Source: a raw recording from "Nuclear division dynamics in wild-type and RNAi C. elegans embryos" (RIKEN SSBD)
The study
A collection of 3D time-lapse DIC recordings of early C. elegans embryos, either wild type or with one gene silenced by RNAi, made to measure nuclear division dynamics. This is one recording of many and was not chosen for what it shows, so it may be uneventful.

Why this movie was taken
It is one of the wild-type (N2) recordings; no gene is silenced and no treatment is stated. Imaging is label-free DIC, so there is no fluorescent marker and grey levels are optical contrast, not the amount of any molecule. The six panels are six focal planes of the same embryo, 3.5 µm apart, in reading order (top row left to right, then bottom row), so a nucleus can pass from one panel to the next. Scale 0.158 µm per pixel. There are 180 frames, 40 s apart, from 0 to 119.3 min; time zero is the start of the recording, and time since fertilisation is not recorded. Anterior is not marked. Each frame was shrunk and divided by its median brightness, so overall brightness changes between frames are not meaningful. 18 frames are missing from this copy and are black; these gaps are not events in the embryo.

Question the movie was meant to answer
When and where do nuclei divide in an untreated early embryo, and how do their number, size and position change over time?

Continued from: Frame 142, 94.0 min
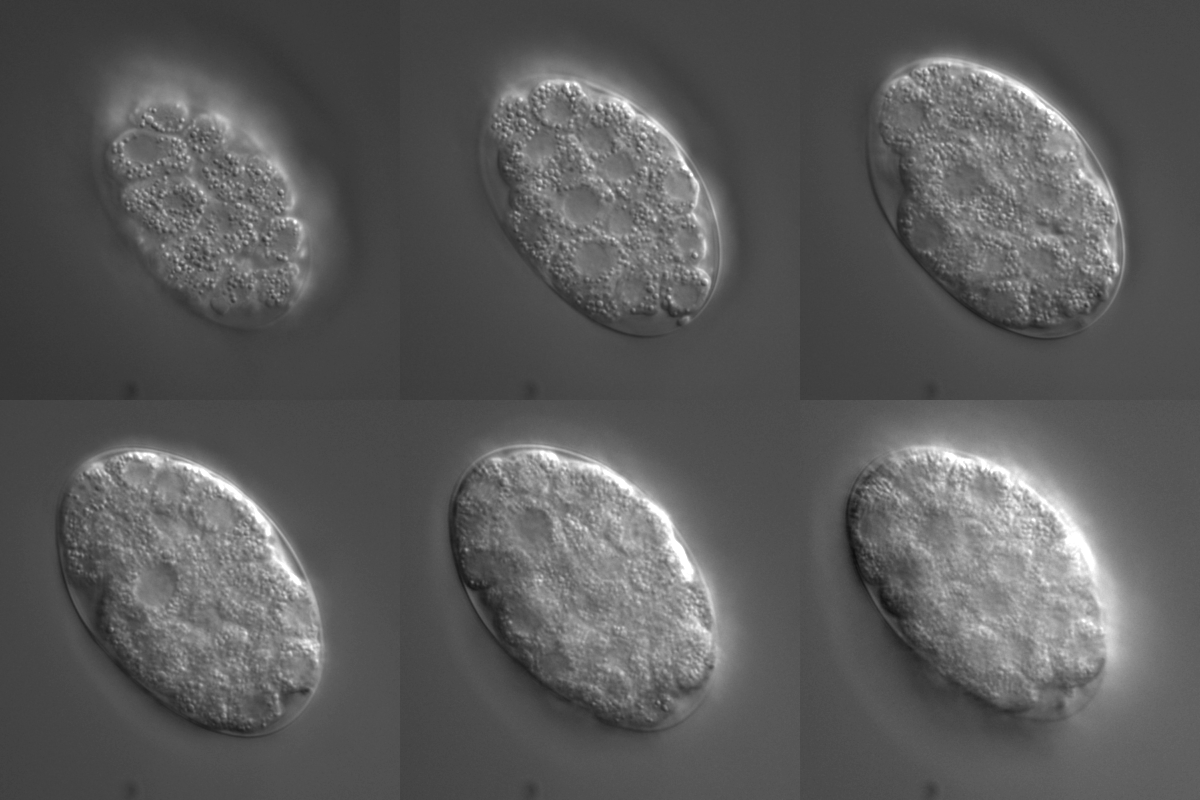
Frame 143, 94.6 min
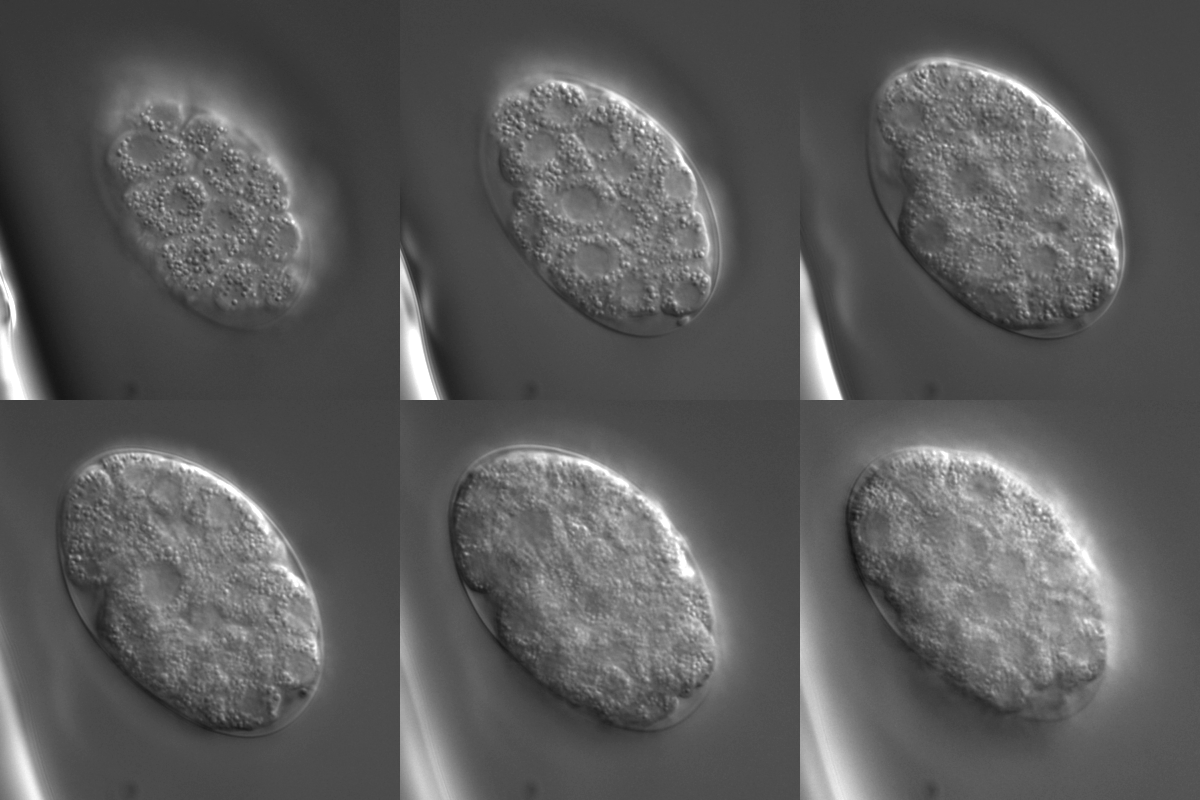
The embryo is still mostly in interphase after the AB round, and 40 s brings no clear new division. The large nucleus in the fourth plane keeps its round outline, so its cell still shows no sign of entering mitosis. In the first plane, the elongated nuclear clearing has become slightly more drawn out rather than rounding up. No furrow or paired clearing accompanies it, so a change in nuclear shape or depth remains as likely as early mitosis.

Several cell contacts look more deeply notched, including two along opposite flanks and one near the probable posterior tip. Cortical tension may be rounding these cells, or the cells may be sliding past one another. However, a bright edge, probably a bubble or fluid boundary in the mount, entered beside the egg in this same frame, so a slight focus shift could also expose these clefts. The eggshell keeps its shape, and closure over the ingressing cells is not visible.

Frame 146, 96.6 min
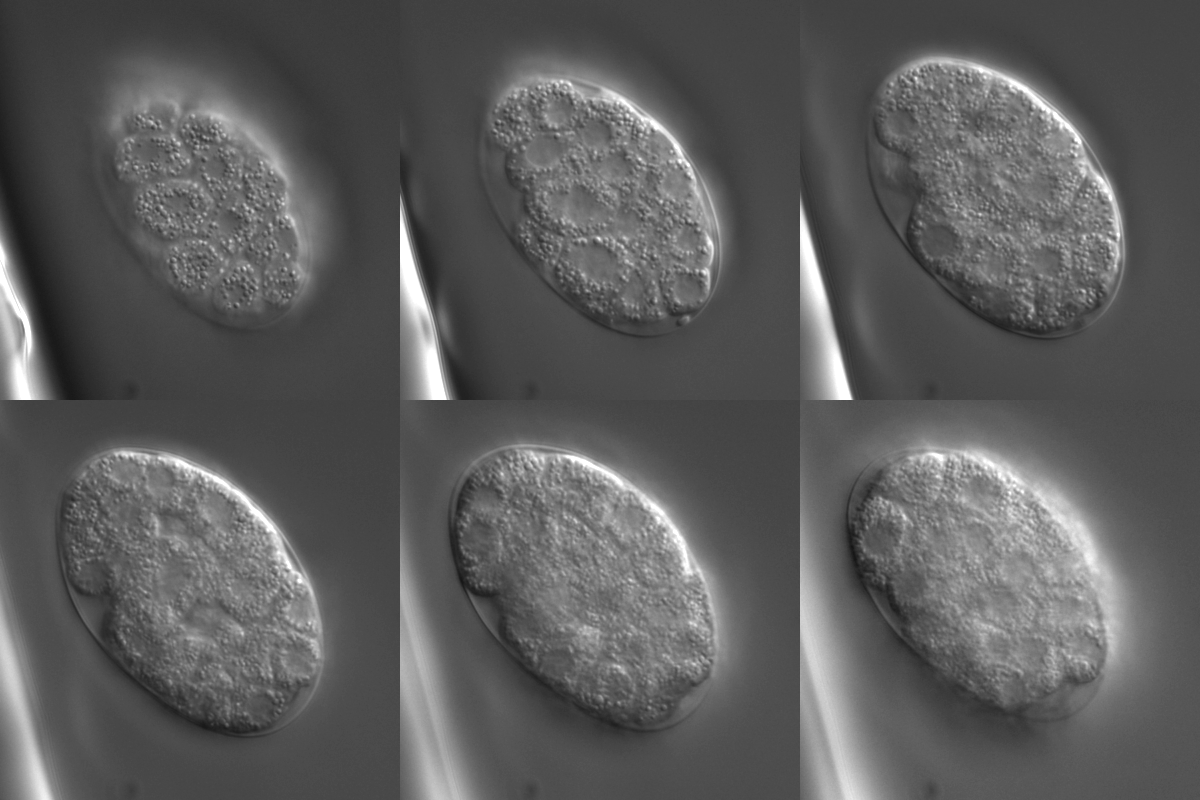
The AB descendants are settling into interphase while the slower cell in the embryo's interior is probably entering mitosis. In the fourth plane, its large nucleus kept a round outline through 95.3 min, was fainter at 96.0 min, and by 96.6 min has become an elongated granule-free area without a rim. Envelope breakdown would do this within one or two frames, though a depth change could contribute. The pale wedge beside it was already there at 94.6 min while the nucleus was round, so it is probably a narrow space between cells and not part of the mitosis. No furrow or daughter pair is visible. If this is an E daughter, its cycle has lasted about 40 min.

Posterior nuclei in the fifth and sixth planes have become clearer, consistent with continued nuclear swelling after mitosis, although a slight focus shift may contribute. The cleft along the ventral flank persists beneath a bulging posterior cell, while the opposite flank has smoothed, so these contacts are still remodelling unevenly. Closure of surface cells over the interior ones cannot be seen.

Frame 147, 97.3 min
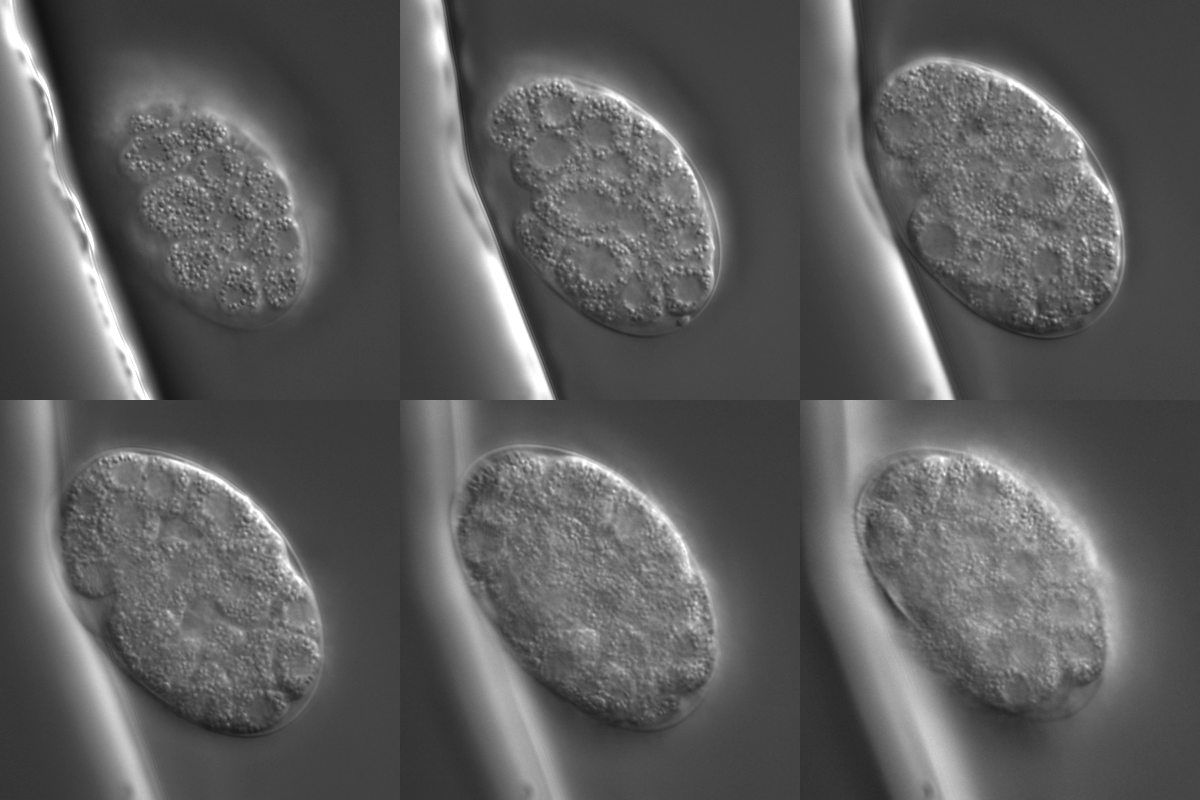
Two large flank cells are probably entering mitosis while the AB descendants stay in interphase. In the second plane, the first cell's clearing has lost its rim and stretched into an ellipse across the cell, which fits a spindle forming after envelope breakdown; its neighbour's clearing is still large and round. Both exclude yolk whether they are nuclei or spindle regions, so the stage rests on their shape. In the first plane, granules now cover both cells' centres, but the fluid or bubble edge has reached the eggshell, and a small shift in depth toward their yolk-rich caps would explain that. No furrow is visible in either.

The same shift makes the slow interior cell harder to read. Its fourth-plane region still has no round nucleus, furrow or daughter pair, so its mitosis remains probable but unsupported by any later step. Other nuclei stay clear, including a large one in the third plane beside the flank cleft. That cleft persists beneath the bulging posterior cell, while the eggshell shows no obvious deformation.

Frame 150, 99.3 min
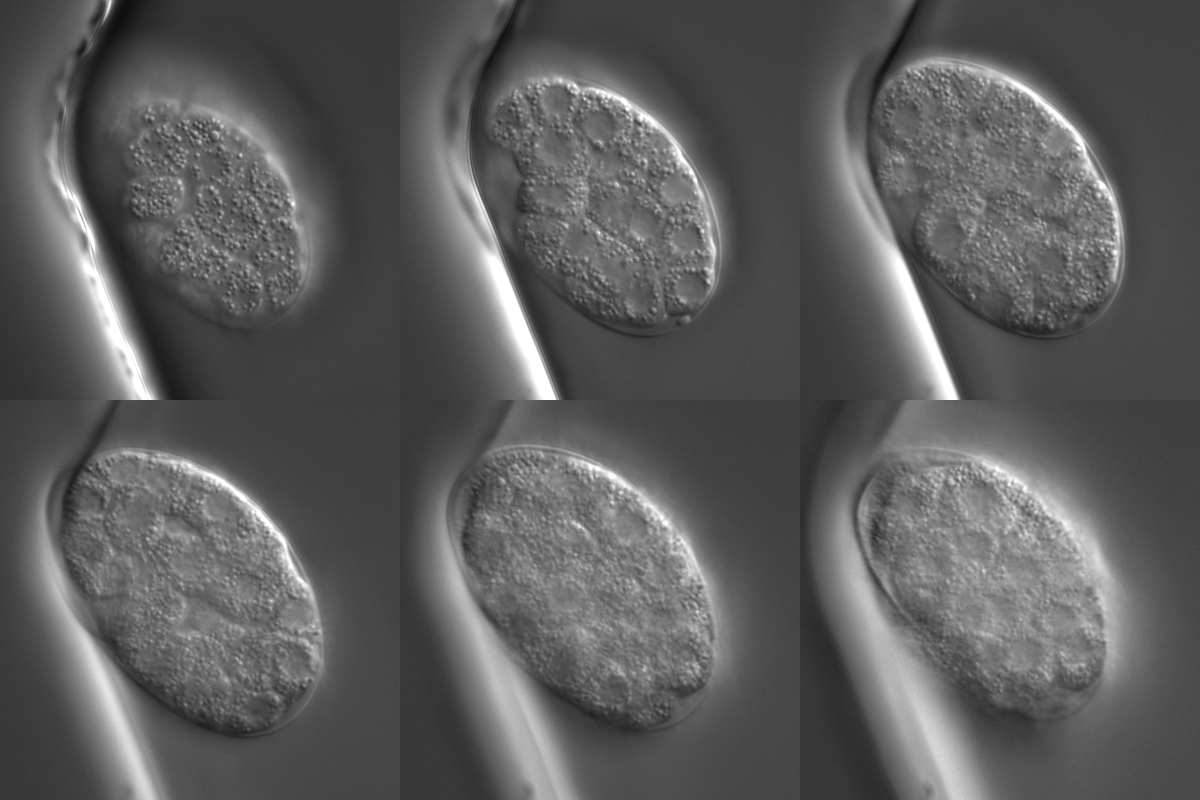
Two large flank cells are dividing after the AB round, one slightly ahead of the other. In the second plane, the first cell's clearing was elongated at 97.3 min and stretched into a band across the cell by 98.0 min. By 99.3 min a granule-rich partition separated a small outer cell from an inner one, and in the first plane a deep cleft sets that outer cell apart. This sequence fits spindle elongation followed by cytokinesis.

Its neighbour's round clearing lost its rim by 98.6 min and is now drawn out obliquely, probably in anaphase, though no furrow is clear.

Both may be MS granddaughters, giving a cycle of about 22–24 min since the presumed MS daughters divided, but the lineage is not traced. Surrounding smaller cells, probably AB descendants, keep round interphase nuclei. The fluid edge now wraps the posterior end and adjoining ventral flank, so the vanished fourth-plane flank cleft may reflect shifted depth. The slow interior cell cannot be followed reliably through it.

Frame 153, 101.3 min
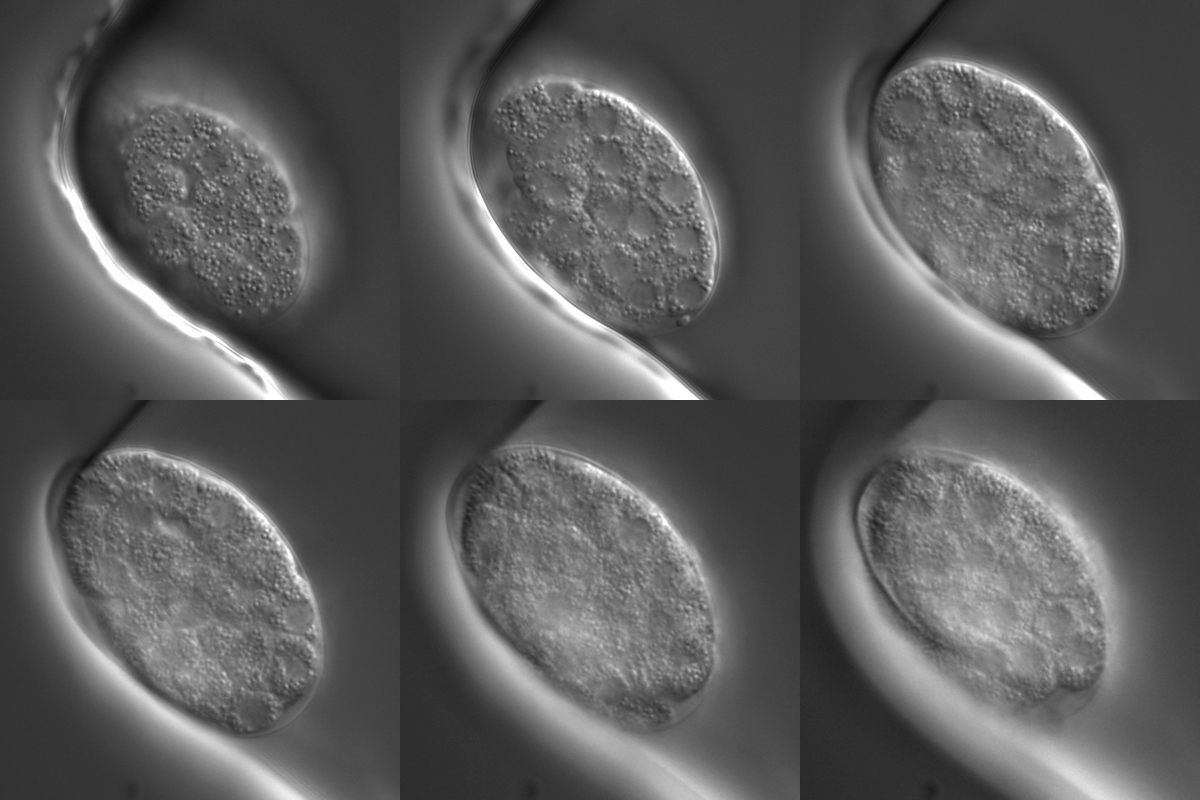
The two presumed MS granddaughter divisions are finishing, and their daughters appear to be returning to interphase. In the first plane, the neighbour that was still elongating at 99.3 min had been partitioned by 100.0 min, when deep clefts set off rounded, yolk-filled cells along the flank. That supports the anaphase reading, and places its cytokinesis within about a minute of the first cell's. By 101.3 min these cells press closer together and leave only a small pit between them, probably as cortical tension relaxes and adhesion spreads the contacts. Compact round clearings lie among them in the second plane, consistent with reformed nuclei, though one frame is missing and sister pairs cannot be assigned securely.

Anterior cells, probably AB descendants, keep clear nuclei in the second and third planes, so no new AB round has begun. The slow interior cell still shows no nucleus or daughter pair. The fluid edge now runs along the whole flank and blurs the deeper planes, so nuclei fading there cannot be read as mitosis, and ingression cannot be followed further.

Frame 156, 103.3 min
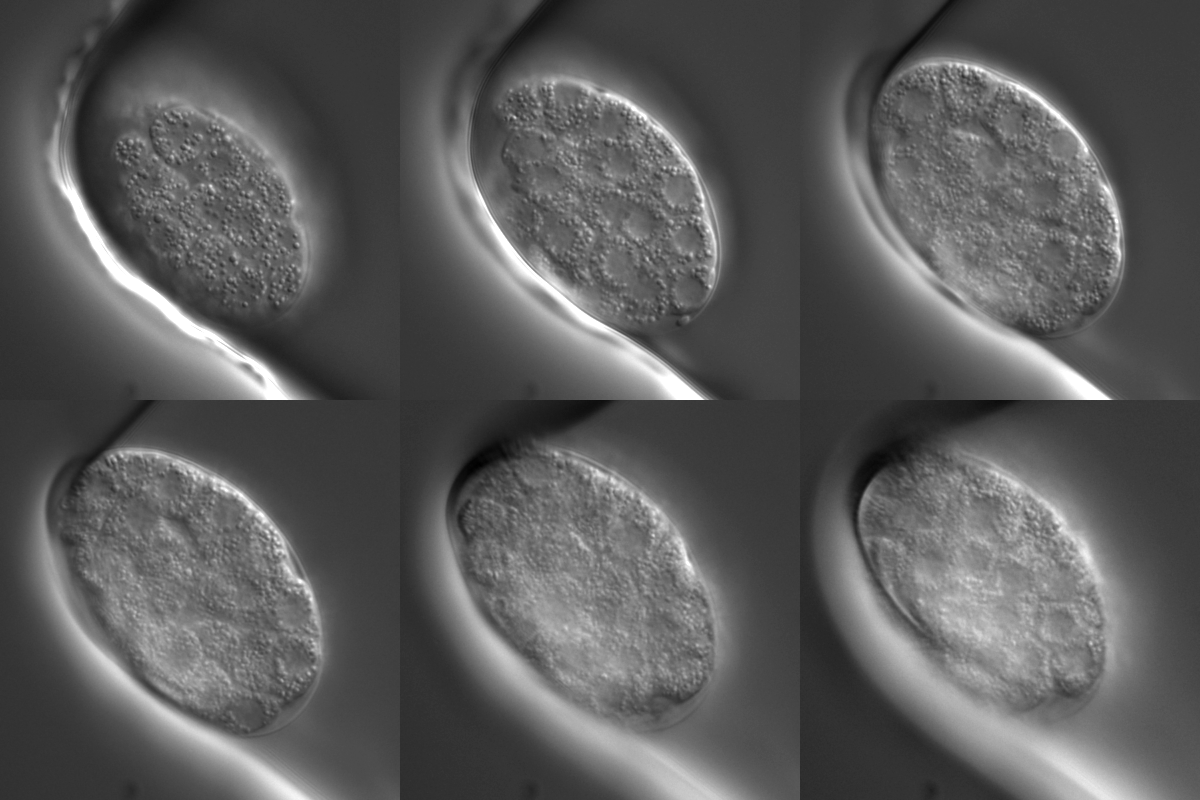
The newest daughters along the flank are settling into interphase, and no new AB round has started. In the first plane, the pit between the presumed MS descendants has closed by 103.3 min, leaving a nearly continuous yolk-rich surface, as expected when cortical tension falls and adhesion extends the contacts. Smooth round nuclei lie beneath in the second plane, consistent with envelopes having reformed and nuclear import having resumed. Anterior nuclei in the third plane also stay clear.

Two rounded, granule-filled lobes, one small and one larger, now stand out at the posterior end of the first plane. They could be cells rounding or bulging into the shell space, but a frame is missing just before they appear, and the flank notch now shows in the fifth plane as well as the fourth, so a depth shift may have exposed them. No division there is shown.

A round nucleus in the fourth plane toward the posterior has kept its outline since 100 min, so it is simply in interphase and says nothing about the slow interior cell's division. Ingression cannot be followed through the blurred deep planes.

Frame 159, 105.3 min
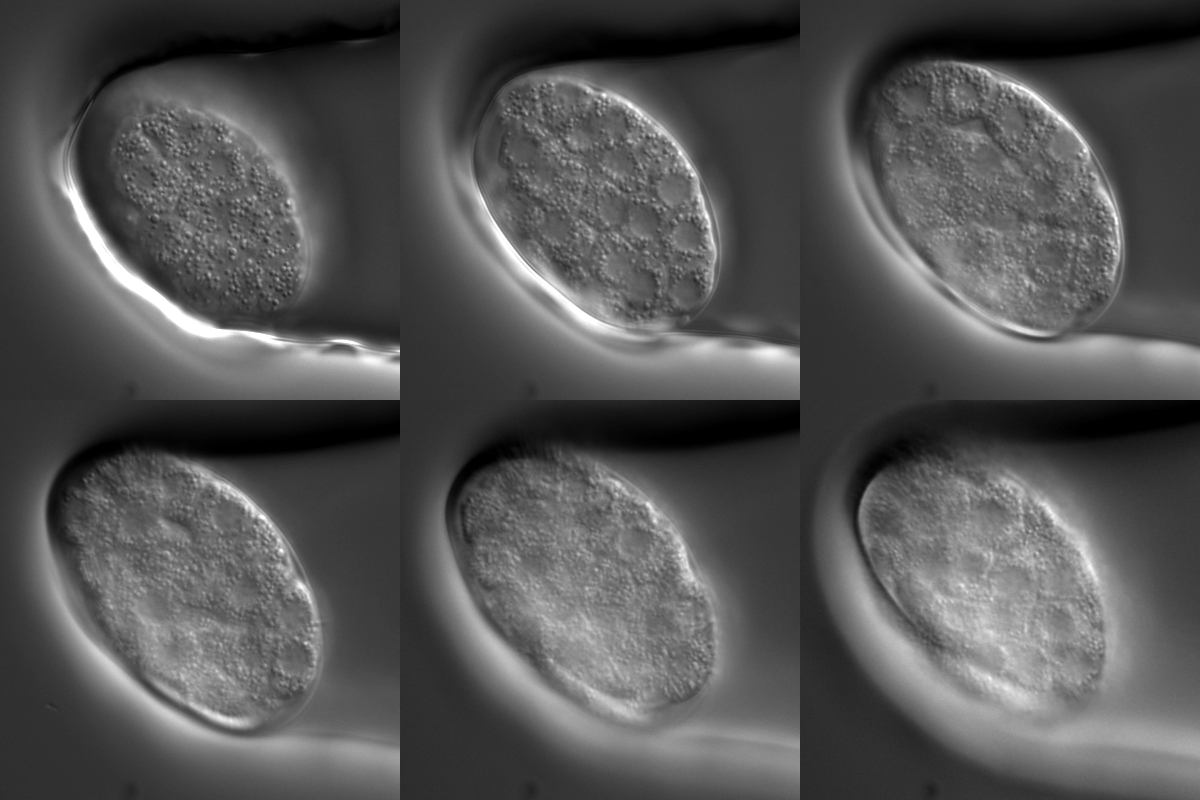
The embryo is still in interphase between AB rounds, with nuclei growing and no definite new division. In the second plane, the presumed MS descendants and their neighbours have larger, crisper nuclei than at 103.3 min, as expected while import continues after mitosis. A flank nucleus in the fifth plane also becomes distinct by 105.3 min. Part of this clarity may be optical, because the fluid edge jumped to a new position around the egg by 104.6 min.

The two posterior lobes persisted at 104.6 min, but by 105.3 min the smaller one no longer stands apart. The cells may have flattened against each other, or tilted out of that plane; neither divided visibly. A dark seam beside a pale gap now separates surface cells toward the posterior from deeper ones in the third plane. It could be a narrow space between cells, but on its own it does not show inward movement.

The round posterior nucleus in the fourth plane is still there with a similar outline, so its cell remains in interphase too.

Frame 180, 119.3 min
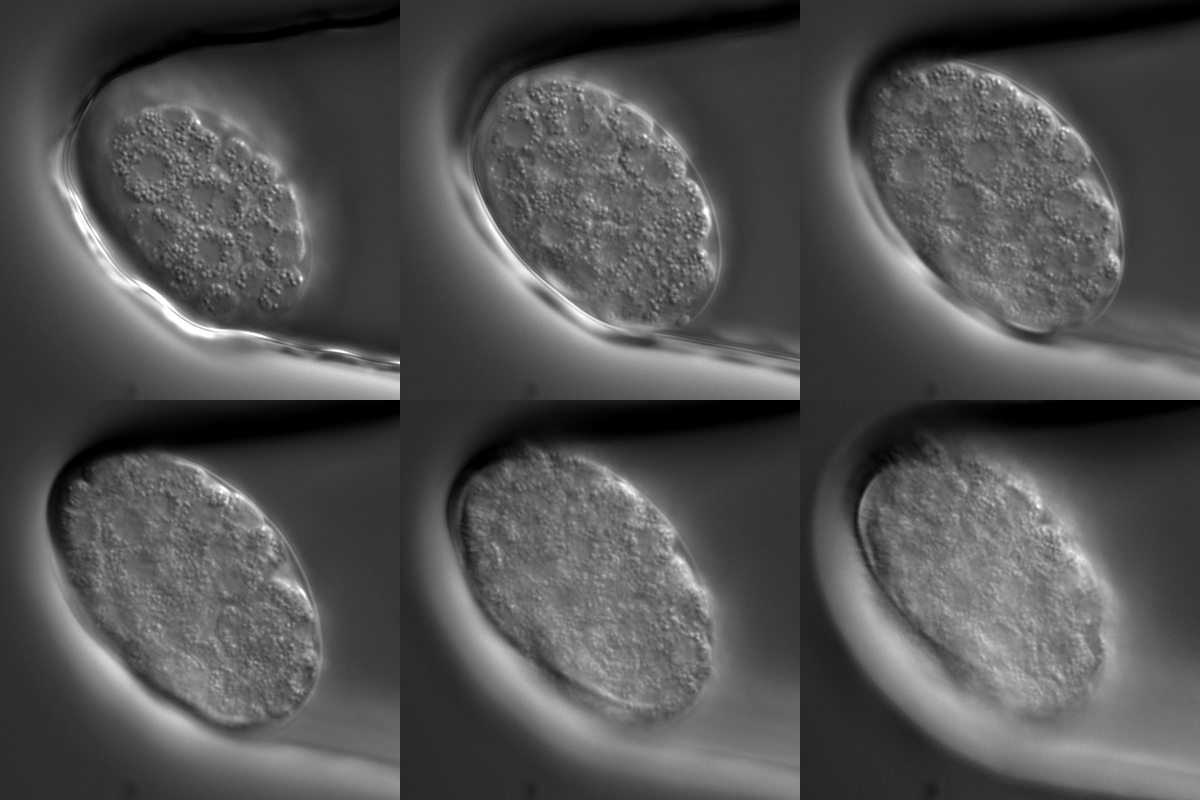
Another AB division round has begun and may be finishing, while other cells stay in interphase. Nuclei along the flank and in the middle planes stayed clear until about 114.6 min. Many then lost definition at 115–116 min, notches multiplied along the dorsal flank, and by 117.3–119.3 min the cells there bulge as small, separate lobes in the first four planes, as expected when mitotic cells round up and cleave. If this is AB's round, about 27 min separate it from the last cleavage, against about 25 before, so the cycle is still lengthening slightly. Sister pairs and a cell count cannot be read securely.

Several yolk-rich cells now show large, rimmed nuclei in the first plane. The most posterior was visible from 110.0 min and persisted while the flank changed, so its cell is probably on a slower clock. Two nuclei in the third plane, deep in the interior, also kept their outlines throughout; they may belong to E granddaughters, which in other work also have a G2 phase (PMC9641140), but their parentage was not followed. A depth shift may have helped fade the deepest cells, whose outlines were clearest at 110.0 min. Closure of the surface over the interior cells is not resolved as the recording ends.

